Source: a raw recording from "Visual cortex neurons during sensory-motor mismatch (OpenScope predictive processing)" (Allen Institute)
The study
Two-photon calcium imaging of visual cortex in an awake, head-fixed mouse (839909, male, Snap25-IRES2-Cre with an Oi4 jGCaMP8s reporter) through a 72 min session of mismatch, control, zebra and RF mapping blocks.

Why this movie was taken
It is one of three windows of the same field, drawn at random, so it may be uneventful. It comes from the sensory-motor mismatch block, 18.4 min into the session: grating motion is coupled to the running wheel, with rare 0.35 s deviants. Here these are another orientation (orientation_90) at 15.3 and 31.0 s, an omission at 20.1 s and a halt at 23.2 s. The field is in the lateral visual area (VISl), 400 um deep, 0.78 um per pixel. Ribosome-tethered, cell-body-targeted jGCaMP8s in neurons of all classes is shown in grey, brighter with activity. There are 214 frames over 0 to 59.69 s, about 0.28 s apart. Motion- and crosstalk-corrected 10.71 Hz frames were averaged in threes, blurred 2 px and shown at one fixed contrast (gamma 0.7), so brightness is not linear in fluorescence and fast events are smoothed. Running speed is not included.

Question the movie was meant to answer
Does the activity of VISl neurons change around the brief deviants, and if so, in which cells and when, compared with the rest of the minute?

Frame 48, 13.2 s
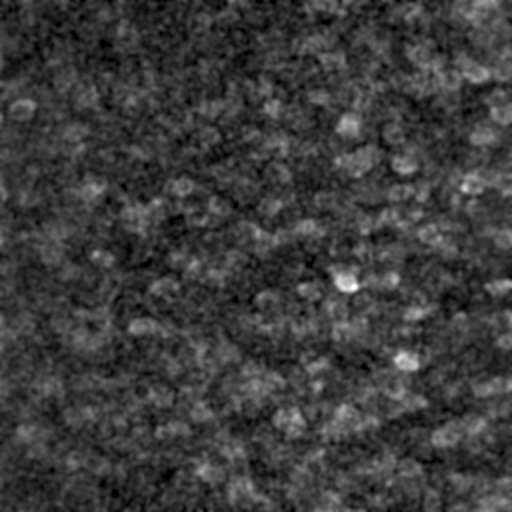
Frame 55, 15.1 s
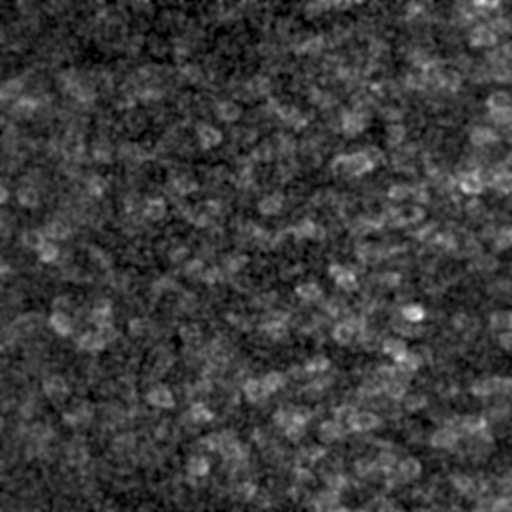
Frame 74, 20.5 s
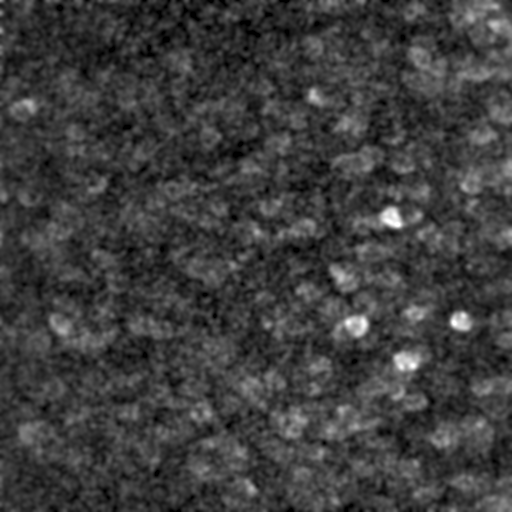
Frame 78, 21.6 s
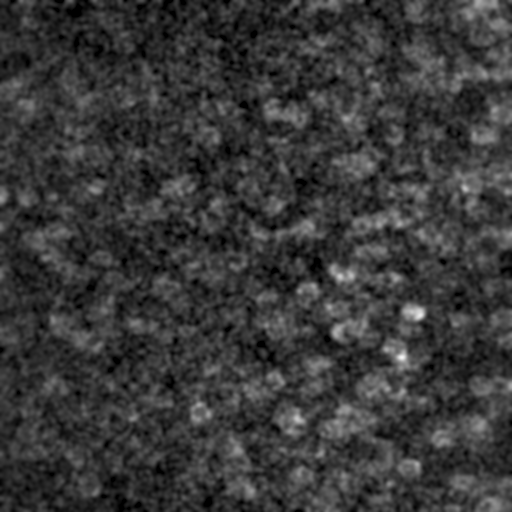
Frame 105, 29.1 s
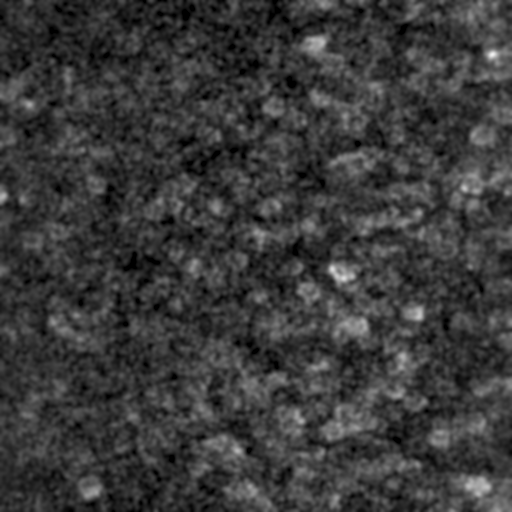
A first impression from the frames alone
Two neurons switch on together just after the omission and did so at another omission. At 20.5 s, 0.4 s after omission onset, several somata are abruptly bright. The notes put the trio near rest at 20.2 s and again at 21.0 s, with steady focus. The upper neuron is otherwise nearly silent this minute. The notes record the same upper-lower pair firing at another closed-loop omission but the upper cell silent at three open-loop ones. Inference: stimulus loss, the grating's return at about 20.45 s, prediction error or a movement change could each explain it.

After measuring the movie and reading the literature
Two visual neurons fire when a grating vanishes
In one mouse, two visual-cortex neurons about 110 um apart lit up together at both of the two moments when a striped pattern moved by its running briefly vanished; one of them stayed quiet at three blanks in a replayed movie, but movement was not recorded here and the cause is untested.

Two things cannot be tested here: running is not recorded, and there are only two closed-loop omissions. What follows is a sighting in two cells of one mouse, with the cause open.

A grating moved by the mouse's own running vanished for 0.35 s at 20.1 s. In frames labelled 20.46 and 20.74 s a few somata in VISl lit up, then went dark by 21.02 s. The upper cell rose from 1.3 to 18.4 robust SD; the lower, 110.6 um away, from 2.0 to 8.1. Registration and sharpness were steady, and nine aperture and neuropil settings agree. Averaging and blur could not make such events, though they limit timing to 0.28 s.

The pair repeats at the one other closed-loop omission (+7.4, +6.0), and nowhere else in that minute as strongly. The third cell does not. Because the cells were chosen in window 1, only this second event is a test. Two of 309 merged regions pass at both omissions (P = 0.015 by shifting times), and the upper cell alone of 338 has its largest event after both (1.0% of shifts). Most responders do not repeat: 6 of 8 and 10 of 12 respond at one omission only.

The upper cell ignores 2 of 2 halts and 5 of 5 orientation changes. In window 2 it has peaked in a frame labelled 0.09 s before the grating returns, while orientation cells are flat at that phase before their own stimulus. Loss of the grating is therefore a likelier trigger than its return. This is an inference.

The upper cell is below threshold at 3 of 3 open-loop omissions in good focus. That does not show prediction error. Across all cells, the first two open-loop omissions resemble the closed-loop ones (r 0.17-0.31) as much as those resemble each other (0.23), with shared responders. Published work asks for closed and open loop to be compared in running animals.

Movement or arousal is the main rival. A bout index is raised at both omissions, the lower and right cells follow bouts, the pair fires together once at 55.8 s without an omission, and 4 of 12 window 2 responders, the lower cell among them, also respond at an orientation deviant. The upper cell itself is not bout-modulated.

Nearest known: excitatory cells at middle depth of LM respond to omitted images, and OFF responses are the proposed source elsewhere in visual cortex. I rate this a new case of a known kind. Averaging every omission at 10.71 Hz with running speed would settle it.

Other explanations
1. Movement or arousal change at the omission (about 25%).
For: L and R rise in population bouts (+5.1, +2.7). The bout index is raised at both omissions (0.95 in window 1 frame 74, non-bout -0.05 +/- 0.36; 0.45-0.63 in window 2). U and L co-fire at 55.8 s without an omission. 4 of 12 window 2 responders also respond at the orientation deviant.
Against: U is not bout-modulated (-0.18), and the window 1 index is back to 0.2 one frame later. Needs running data; cannot be run.

2. Response to the grating's return (about 10%).
For: window 1 rises in the frame labelled +0.36 s.
Against: window 2 timing against three orientation cells.

3. True sensorimotor prediction error needing coupling (about 5%).
For: U 2 of 2 closed, 0 of 3 open.
Against: U shows nothing at the closed-loop halt (1.3). Across all cells, closed-open omission patterns correlate as well (0.17, 0.21, 0.24, 0.31 for the first two open omissions; 0.09 and 0.01 for the third) as the two closed ones do (0.23), and 3 and 2 of the 12 window 2 responders respond at the first two open omissions. So only U, not an ensemble, looks closed-loop selective. Window3 is 34-39 min later with running unknown.

4. Focus loss explaining U's open-loop silence (unlikely): patch correlation 0.94 (median ROI 0.91).

5. Chance, selection or processing artefact (about 5%). U and L were picked because they fired in window 1, so only window 2 is a test (P about 0.005-0.015, one event).

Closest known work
PMC11787536 (opened in passages): nearest. Unexpected omissions of flashed images, two-photon, V1 and LM. Excitatory cells overall did not respond 'except for those in the middle depth of LM'; VIP cells did robustly. Same: lateral area, rare blanks, imaging to about 375 um. Differs: flashed images in a task, averaged trials, no wheel coupling. Left as new here: only an instance with a wheel-coupled grating in 2 cells at 2 omissions.

PMC12094227 (opened in passages): visual cortex omission activity best explained by OFF responses plus possible temporal expectation. Same explanation as favoured here; spikes, flashed images.

PMC8655498 (opened in passages): halts drive V1 neurons in open loop, more when running, explained by feature tuning. Differs: halts, V1.

PMC10632662 (opened in passages): mismatch selectivity needs closed against open loop, both running. This record cannot do that.

PMC10849505 and PMC7043888 (abstract openings only): V1 L2/3 activity at omitted stimuli after sequence learning; VIP dynamics with experience.

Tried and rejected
- Motion, focus, duplicate frames: rejected.
- ROI radius and neuropil weight: no effect on the result (9 settings).
- Averaging, blur, excerpting: triple averaging and the 2 px blur cannot create isolated bright somata 110 um apart in two windows, but averaging limits timing to 0.28 s, display clipping hides U's peak, and gamma distorts size. Three random minutes give only 2 closed-loop omissions, so excerpting could exaggerate reliability.
- The trio as a unit: rejected, R does not repeat. The left cell near (363,324), bright in frame 74, is active intermittently all minute.
- A closed-loop-specific ensemble: not supported (pattern correlations and overlaps).
- U and L as a fixed pair: r = 0.02 in window 1 outside the omission, 0.28 in window 2, 0.13 in window 3.
- Generic deviant cell: rejected for U, not for L.

